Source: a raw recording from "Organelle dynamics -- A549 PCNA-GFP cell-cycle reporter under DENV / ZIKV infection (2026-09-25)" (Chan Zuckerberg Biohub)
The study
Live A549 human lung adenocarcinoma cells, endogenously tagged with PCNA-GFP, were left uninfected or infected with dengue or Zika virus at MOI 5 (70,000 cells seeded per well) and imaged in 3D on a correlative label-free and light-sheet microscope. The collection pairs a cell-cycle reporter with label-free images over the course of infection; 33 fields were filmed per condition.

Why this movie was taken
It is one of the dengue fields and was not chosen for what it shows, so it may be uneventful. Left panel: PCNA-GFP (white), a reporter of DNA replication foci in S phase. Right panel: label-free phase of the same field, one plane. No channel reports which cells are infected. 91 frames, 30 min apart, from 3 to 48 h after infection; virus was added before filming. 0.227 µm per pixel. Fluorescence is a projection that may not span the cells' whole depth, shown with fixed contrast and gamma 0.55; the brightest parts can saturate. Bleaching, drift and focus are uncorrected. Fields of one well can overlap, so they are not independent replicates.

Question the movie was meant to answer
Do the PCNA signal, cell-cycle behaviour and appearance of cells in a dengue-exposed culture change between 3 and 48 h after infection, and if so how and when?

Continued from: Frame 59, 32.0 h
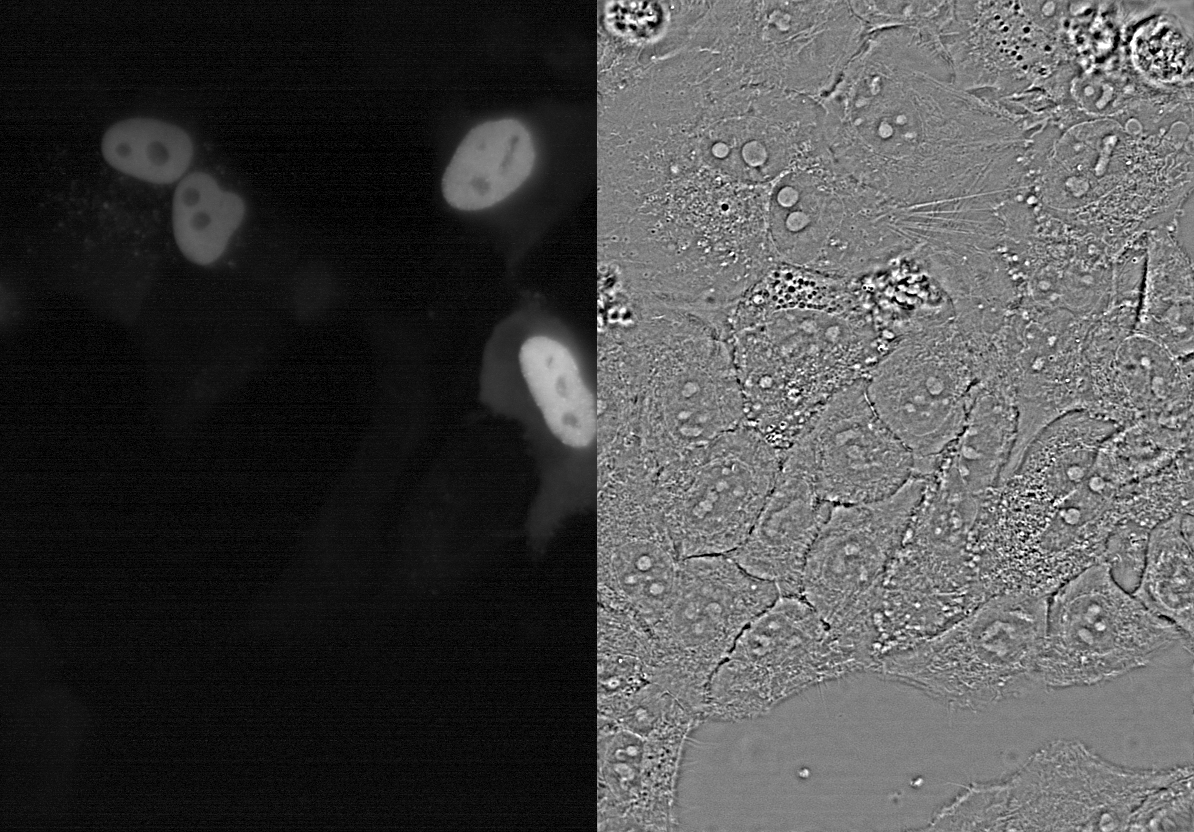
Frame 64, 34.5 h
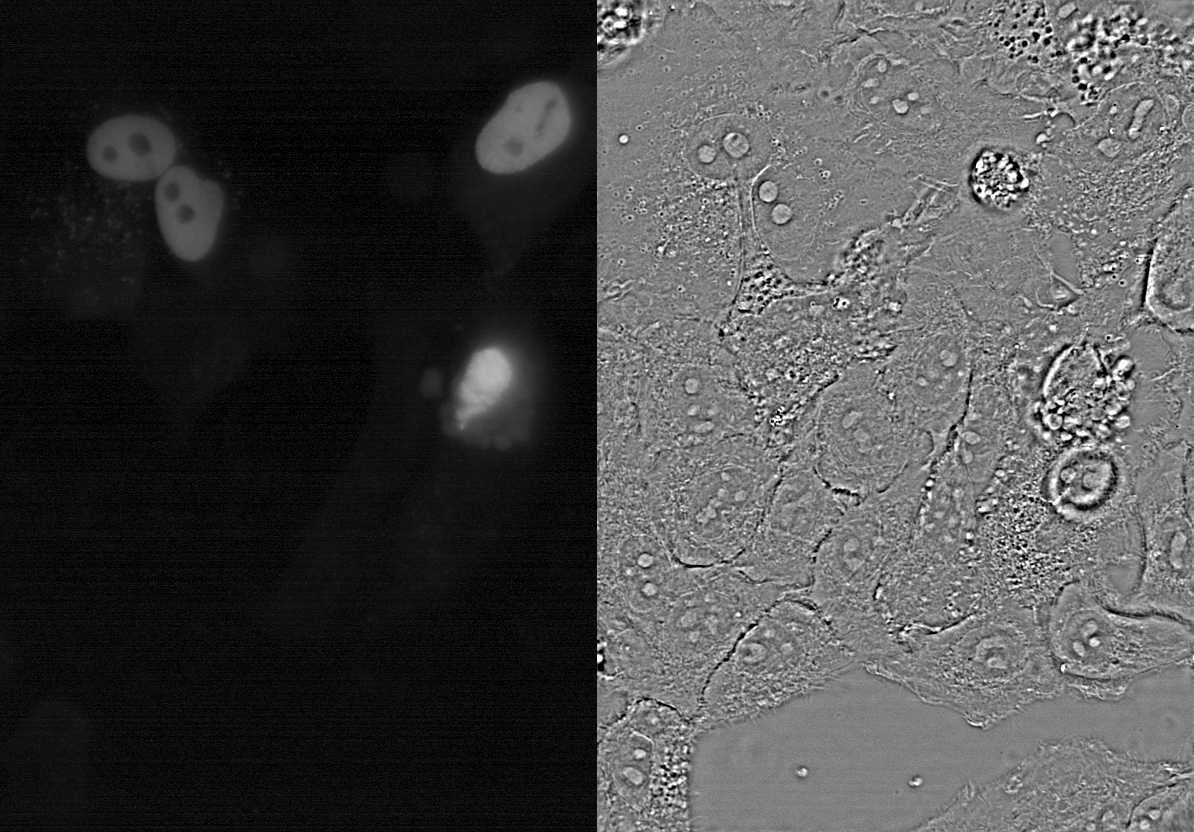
The lagging PCNA-positive cell has died, very probably by apoptosis, about 8 h after its foci faded and without a visible mitosis. At 34.0 h its nucleus is still smooth and oval with clear nucleolar voids. By 34.5 h the cell has pulled in its processes into a blebbed body, with dim GFP in the blebs and a smaller, crumpled nuclear mass. That mass holds only about half the PCNA the nucleus had half an hour before, so protein has probably escaped into the blebs as the nucleus collapsed; mitosis would instead spread PCNA through a rounded cell. Its 18 h of foci without a late-S pattern hints at replication stress, but cannot identify dengue as the cause.

Farther up, a droplet-lined, non-reporter cell also probably dies, from a knobbly cluster at 34.0 h to a compact granular sphere at 34.5 h.

Below the dying PCNA-positive cell, a non-reporter cell thickens from 32.5 h and slides across its flat, droplet-rich neighbour with three bright nucleoli. At 34.5 h it is a smooth sphere within that neighbour's outline, lying on it or pushing into it as in entosis; mitotic rounding is also possible.

The first PCNA-positive nucleus to lose its foci remains smooth and undivided about 15 h later, supporting a block before mitosis. The paired nuclei are unchanged.

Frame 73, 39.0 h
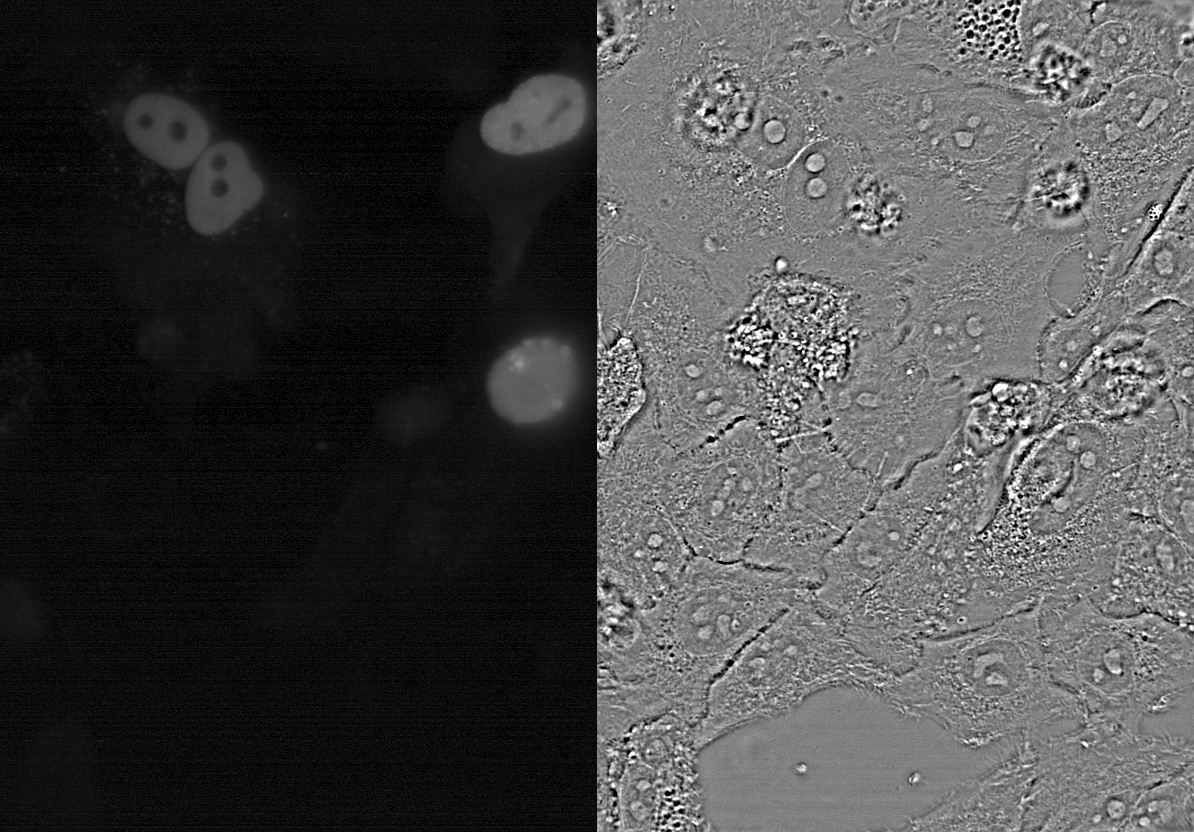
Apoptosis of the lagging PCNA-positive cell is now well supported. By 35.0 h it has broken into several GFP-filled bodies; by 36.0 h a compact, spotted sphere lies there, then swells into a smoother, dimmer one by 39.0 h. Evenly spread PCNA suggests the nuclear barrier has failed, and the swelling probably reflects secondary necrosis with the outer membrane still partly holding protein. A dense, non-reporter remnant beside it from 36.0 h may be another death.

The droplet-rich cell below the paired nuclei contracts and becomes a blebbed cluster at 37.5 h, then a compact granular body with rounded remnants on it by 38.0 h. Death is likely, though it stays attached. Granular bodies over the paired nuclei's cell are probably settled remnants, since both nuclei stay smooth and intact.

The smooth rounded cell does not divide. It is ringed by a bright halo, then becomes oval with its own nucleus visible, and for over 4 h it stays within the outline of the flat droplet-rich cell, whose nucleoli remain beside it. A living cell lodged in another, as in entosis, is plausible, although lying on top would look similar.

The surviving PCNA-positive nucleus has been smooth and undivided for about 20 h. Surviving cells narrow the lower gap, so motility persists. Deaths are accumulating.

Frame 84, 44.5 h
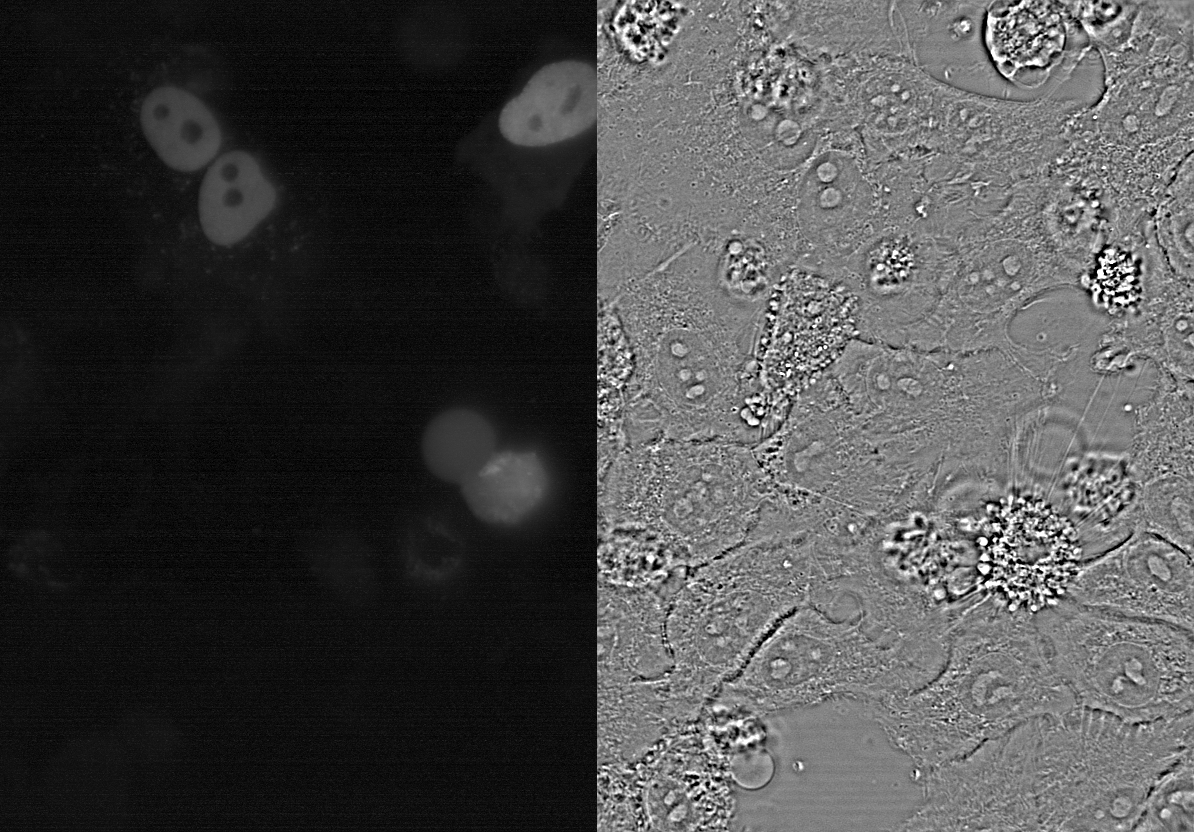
Death is accelerating, yet division has not stopped. In the sheet below the dead PCNA-positive cell, one cell pulls in its edges at 42.0 h and is a compact granular cluster by 42.5 h. At 44.5 h the flat droplet-rich cell that carried the smooth rounded cell collapses into a large blebbed body, with fibres stretching back across newly bared substrate, which marks death in place, probably apoptosis. The rounded cell had kept a clear outline and nucleus to 44.0 h; only a blurred disc beside the body may mark it now. Another droplet-filled cell at the upper edge collapses at 42.5 h and opens a gap by 43.0 h. A further remnant near the right edge may have drifted in.

Beside that gap a flat cell divides: it contracts around a central bar, probably the metaphase plate, at 43.0 h, is two bodies at 43.5 h, and two flat nucleated daughters lie there by 44.0 h.

The dead PCNA-positive cell bulges at 40.0 h and carries a smooth balloon from 41.0 h. Even, dimmer GFP fills it while the spots stay behind, so soluble PCNA has probably flowed into a membrane bleb, supporting secondary necrosis.

The surviving PCNA-positive nucleus is smooth about 25 h after losing its foci; the paired nuclei are unchanged. Uninfected fields filmed the same way hold far fewer remnants, which weakens phototoxicity as the main cause.

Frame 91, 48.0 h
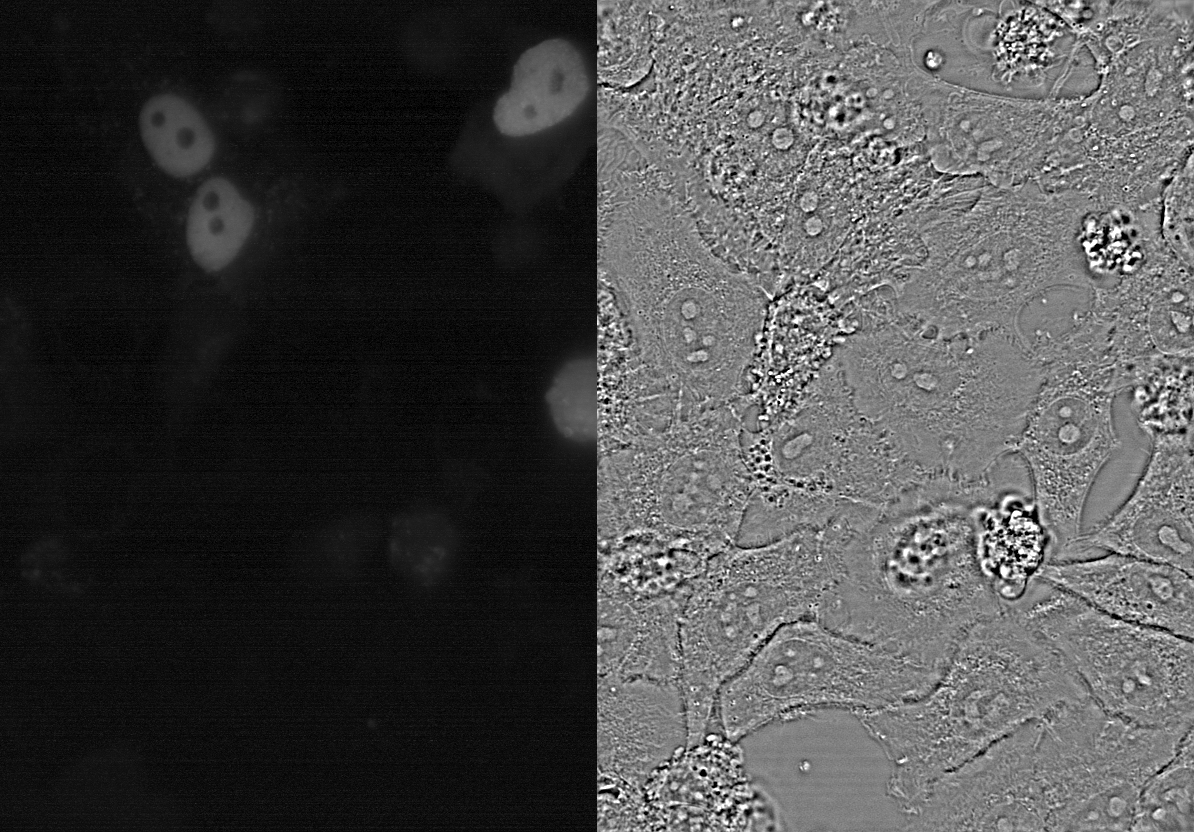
Mitosis and recovery continue to the end, even as death persists. The droplet-rich cell at the lower left is a smooth sphere at 46.0 h, two abutting bodies at 46.5 h and a flattened granular mass by 47.0 h, so it has probably divided. Beside the central remnants, a smooth sphere emerges next to the collapsed droplet-rich cell at 45.0 h, where the long-rounded cell had been. By 47.0 h it has spread onto the bared substrate as a single cell with one nucleus. If it is the same cell, it spent about 12 h rounded without dividing and outlived the cell that carried it; in other work, cells internalised by entosis can remain viable and escape [PMC7563411]. The large blebbed body never respreads, supporting death.

The dead PCNA-positive cell rolls and drifts toward the edge, still holding GFP, so its membrane is not fully open. The surviving PCNA-positive nucleus stays smooth about 29 h after losing its foci, so a lasting block before mitosis is likely. The paired nuclei also stay smooth, but by 48.0 h their cell's cytoplasm abruptly coarsens and its edges draw in, perhaps early contraction or stress.

Overall, death rises from about 23.5 h without culture-wide arrest. About nine remnants lie here at 48 h, against two at most in each of three uninfected fields, which points to the infected well without proving cause.

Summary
PCNA clamps load onto DNA at replication sites and unload when copying stops, so foci mark S phase in the few cells that report clearly. Two smooth neighbouring nuclei acquired foci at 8.5–9 h. Many fine foci gave way to a mesh with rim and nucleolar foci by 16.5 h, the mid-S pattern. The upper nucleus lost its foci at about 19 h and its neighbour at about 26 h, both without the few coarse, bright foci that normally close S phase. The neighbour died at 34.5 h, probably by apoptosis. The upper nucleus stayed smooth and undivided to 48 h. The paired nuclei never formed foci.

Around them, non-reporter cells rounded, divided and respread from about 5 h, with divisions as late as 43–44 h and probably 46–47 h. Probable deaths began at 23.5 h and clustered after 42 h. Survivors kept migrating and narrowed the lower gap.

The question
Yes, with limits. Early on, PCNA and division look normal. From about 19 h, PCNA behaviour departs from that in uninfected fields of the same experiment. There, all nine nuclei followed through the end of S phase passed through coarse, bright late-S foci, and those timed entered mitosis about 1.5–7 h after the foci vanished. In other fields of this dengue well, nuclei finishing S phase by 16 h did the same, but at least three that lost foci at 18.5–23 h, like both here, skipped that stage. This fits replication shutting down unfinished and cells then blocking or dying. Death rises from 23.5 h; about nine remnants lie here at 48 h, against two at most in each of three uninfected fields.

These differences point to infection, but rest on one well per condition with infection unmarked. Other work found all A549 cells infected 28 h after dengue at the same MOI, with little death but less cyclin B1, PLK1 and CDK2 [PMC3966871], which could explain a block before mitosis. Non-reporter cells still divide late, so the block is not culture-wide. Smooth nuclei lasting many hours, droplets and occasional death also occur in uninfected fields, so they are not signatures of dengue.

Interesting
1. Both S-phase nuclei lost their foci from a mid-S pattern, after about 10.5 h in one and 18 h in the other. Virus-driven loss of replication factors or a checkpoint response could explain this. I am confident that the late stage is missing, less so that DNA was left uncopied. Test with EdU, DNA content, γH2AX and dengue antigen in tracked cells.

2. The paired nuclei showed no foci for 45 h and probably share one cytoplasm. A p53–p21 arrest is plausible, since A549 cells are TP53 wild-type and the p21-dependent quiescence described in such lung cancer lines offers a route [PMC11876327]. An uninfected nucleus stayed smooth for about 28 h before entering S phase, so a long G1 also fits. Test with p21 staining, DNA content and p53 knockdown.

3. A cell rounded up within the outline of a droplet-rich neighbour at 34.5 h, and after that neighbour collapsed at 44.5 h a single cell respread from the same place. This could be entosis with escape, or a cell resting on top. I am fairly sure of the sequence, not of internalisation. Test with membrane labels in 3D and ROCK inhibition.

